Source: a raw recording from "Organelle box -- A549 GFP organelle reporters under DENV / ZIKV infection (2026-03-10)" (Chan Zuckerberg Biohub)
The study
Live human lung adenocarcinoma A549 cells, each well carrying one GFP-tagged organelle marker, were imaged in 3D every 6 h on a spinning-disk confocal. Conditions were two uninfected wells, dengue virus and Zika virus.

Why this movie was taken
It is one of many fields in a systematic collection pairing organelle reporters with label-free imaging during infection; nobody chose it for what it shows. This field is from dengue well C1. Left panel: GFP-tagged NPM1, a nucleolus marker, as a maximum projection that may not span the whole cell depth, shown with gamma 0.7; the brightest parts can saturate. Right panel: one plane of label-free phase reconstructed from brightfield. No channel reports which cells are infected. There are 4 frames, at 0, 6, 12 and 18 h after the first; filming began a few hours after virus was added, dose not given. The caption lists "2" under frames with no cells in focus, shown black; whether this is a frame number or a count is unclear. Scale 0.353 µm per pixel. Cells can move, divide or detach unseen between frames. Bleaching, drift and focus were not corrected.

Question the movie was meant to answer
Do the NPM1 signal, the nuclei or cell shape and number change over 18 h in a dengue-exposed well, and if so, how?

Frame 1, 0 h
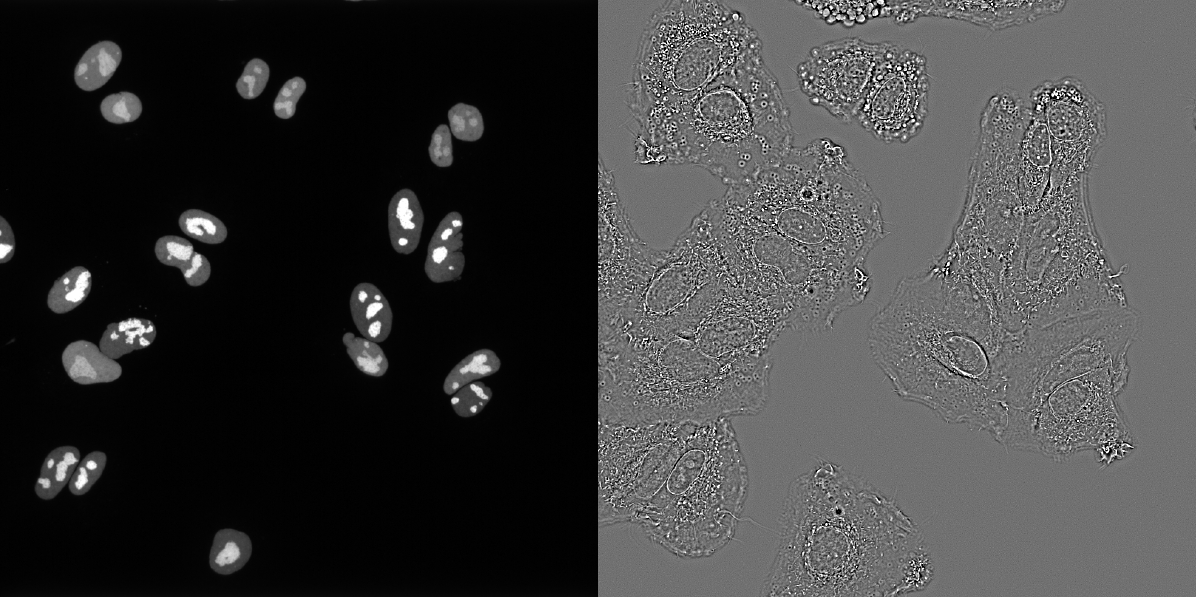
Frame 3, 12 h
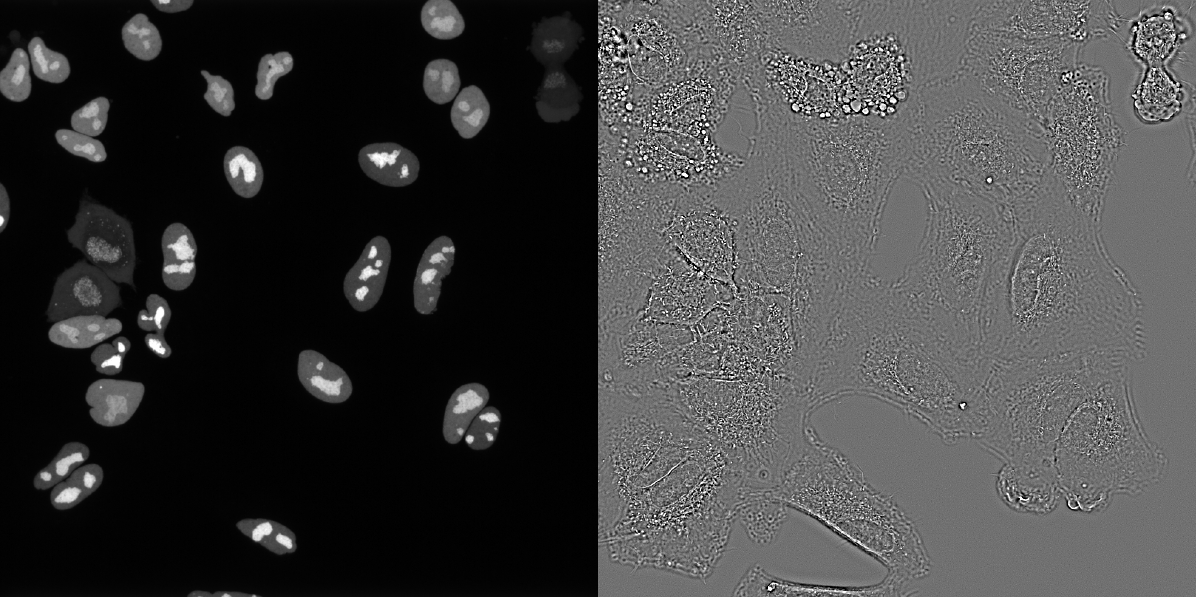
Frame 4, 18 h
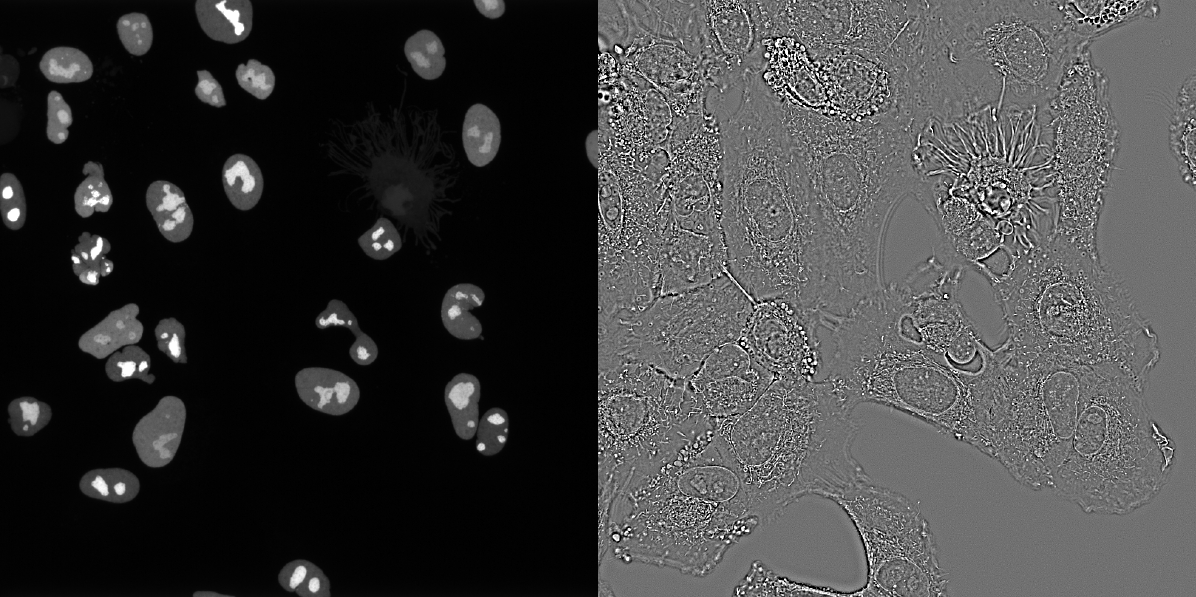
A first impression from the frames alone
Mitotic-exit-like NPM1 state in already spread cells, followed by multilobed nuclei. At 12 h both cells have NPM1 through the cytoplasm, small cytoplasmic puncta and speckled nuclei without a formed nucleolus. They are broad, angular and flat rather than small and rounded. At 18 h two nuclei near that place hold bright, multiple nucleoli, and one is split into many lobes. NPM1 is known to return to nucleoli after mitosis through prenucleolar bodies, which explains the redistribution. The spread shape with so little NPM1 back in the nucleus, and the lobed outcome, suggest slow or faulty mitotic exit: late import, mitotic slippage or missegregation. A similar pair elsewhere in this well reportedly ended the same way, and speckled pairs also occur without virus, so infection may alter only the outcome. A transient import failure outside mitosis remains possible. Identity across the 6 h gap is likely, not proven.

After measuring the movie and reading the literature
Newly divided cells rebuild nucleoli; nuclei turn lobed
Two cells that look newly divided still had about half of their nucleolar protein outside the nucleus, and six hours later two lobed nuclei lay near where they had been; milder leftovers and lobed nuclei also occur in uninfected wells, so ordinary recovery from division is the likeliest reading, although retention as heavy as this was seen only in the dengue well.

What cannot be tested comes first: the 6 h frame is black, and there is no DNA, lamin, import or infection marker. Division, faulty exit and any viral effect are therefore inferences.

What is seen: at 12 h two touching cells hold NPM1 throughout the cytoplasm, with speckled nuclei and no formed nucleolus. The nuclei are small and nearly equal (79 and 81 µm²), and 46% and 52% of projected GFP lies outside them; rings round neighbouring nuclei are near zero. Puncta are supported in one of the two. At 18 h two nuclei with bright multiple nucleoli lie slightly above; one is notched and blebbed, the other a rosette. Neighbour arrangement makes identity likely. Projection cannot create the cytoplasmic signal, but can bias its share and exaggerate lobing.

The cells are best read as sisters just after division (about 75%). NPM1 coats chromosomes in mitosis, and cytoplasmic nucleolus-derived foci vary with cell line (PMC4032110). A younger joined pair, 78-80% cytoplasmic, is in the same frame. Over 12 cells in six hand-picked pairs the cytoplasm-to-nucleus ratio falls as nuclei grow (Spearman -0.80).

Slow or faulty exit is not established. Four of 6 uninfected cells are spread with residual cytoplasmic NPM1 (4-20%). Lobed nuclei occur without virus at 0-6 h. Lobed successors followed 2 of 2 dengue pairs and 1 of 2 uninfected pairs: too few to compare. Slippage is unlikely because there are two separate cells. The nearest opened paper on shape reports blebs forming within 12 h after mitosis in uninfected mouse fibroblasts (PMC13761373); only the A549 NPM1 example is new.

Measurements against this reading: retention near 50% is in 4 of 6 dengue-well cells and 0 of 6 uninfected ones. Both cells of one uninfected pair fall off the trend; one, of the same nuclear area but in a rounder cell, had almost finished import (ratio 0.04 against 0.26-0.40), though hidden depth could contribute. Low-solidity nuclei were more frequent in dengue fields at 12 h (21/62 vs 8/49, p=0.05) and 18 h (24/64 vs 12/54, p=0.11), but less so at 0 h (1/46 vs 4/29). One dengue well, chosen fields, unmatched stages and merged nuclei forbid a conclusion.

The record has no paper. The deciding test is imaging every few minutes with DNA, lamin and import markers in replicate wells, then dengue staining. As it stands this is most likely ordinary mitotic exit, in a line where lobed nuclei also occur without virus.

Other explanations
1. Slow NPM1 re-import relative to re-spreading in the dengue well (about 12%). For: 4 of 6 dengue-well cells and 0 of 6 uninfected cells are spread with ~50% cytoplasmic GFP; one uninfected pair nearly finished import before spreading. Against: single time points at unmatched stages; one dengue well; no infection marker; an uninfected pair is also spread with 17-20% outside. Import rate was not and cannot be measured here.
2. Missegregation producing the lobes (about 10%, can overlap with others). For: rosette in the lower nucleus. Against: similar areas (79, 81 µm²) and compact outlines (solidity 0.91, 0.95) at 12 h. Needs a DNA channel; untested.
3. Mitotic slippage (about 2%). Against: two separate cells with equal nuclei.
4. Interphase import failure or nuclear rupture (about 3%). Against: two adjacent cells together, no formed nucleoli, small nuclei. No import or lamin reporter; untested.
5. Different cells at 18 h (about 10%, affects only the link). Neighbour arrangement argues against.
6. Display artefact for the 12 h cytoplasmic signal (<1%): fixed contrast, normal neighbours. Projection could exaggerate lobing at 18 h.

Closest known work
Nearest opened: PMC13761373 (nuclear blebs; passages): blebs typically form within 12 h after mitosis in live mouse fibroblasts without virus, and often persist. Same: misshapen nuclei soon after division. Differs: blebs with NLS-GFP, not multilobed A549 nuclei with NPM1.
PMC4032110 (Ki-67 and the mitotic chromosome periphery; passages): NPM1/B23 is on the chromosome periphery in mitosis; it cites nucleolus-derived foci (Dundr 1996, 2000) that vary between cell lines. Same: redistribution and foci. Differs: HeLa for the passages on foci, no virus, no lobed outcome in what was read.
PMC12669695 (Aurora A; passages): inhibition bends segregated chromosomes and gives nuclear shape defects. Differs: HeLa, perturbed.
PMC13672370 (mitotic slippage and nuclear deformation), abstract opening only, a check, not opened.
PMC5870926 (KPNA7 depletion, mitotic defects and deformed nuclei), abstract opening only, a check, not opened.
PMC7354628 (DENV/ZIKV protease and nucleoporins), abstract opening only, a check, not opened: a lead for altered import, not about mitotic exit.
Left as new: only the A549 NPM1 example itself, and the untested hint of heavier retention in one dengue well.

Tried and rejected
- First puncta detector missed puncta seen by eye; replaced by a signed-peak test, which supports puncta clearly only in the upper main cell and in both cells of the DENV_15 pair (5 vs 0 each); A1_3 gave 2 vs 0 each, B1_15 none.
- First correlation of nuclear area with cytoplasmic share (-0.97) covered 8 cells and left out the uninfected2_7 pair; with all 12 cells and a ring ratio it is -0.80. The weaker value is reported.
- Conservation of GFP as proof of identity: rejected, because totals double and a projection does not conserve signal.
- Segmentation merged the DENV_15 pair at 18 h (solidity 0.78 for both together) and two of three uninfected2_7 nuclei (0.82; the third alone 0.88). Lobing there is judged by eye, and which two of the three are the daughters is unknown.
- Slippage: rejected, because there are two separate cells.
- Zika fields and the remaining dengue and uninfected fields were not opened.

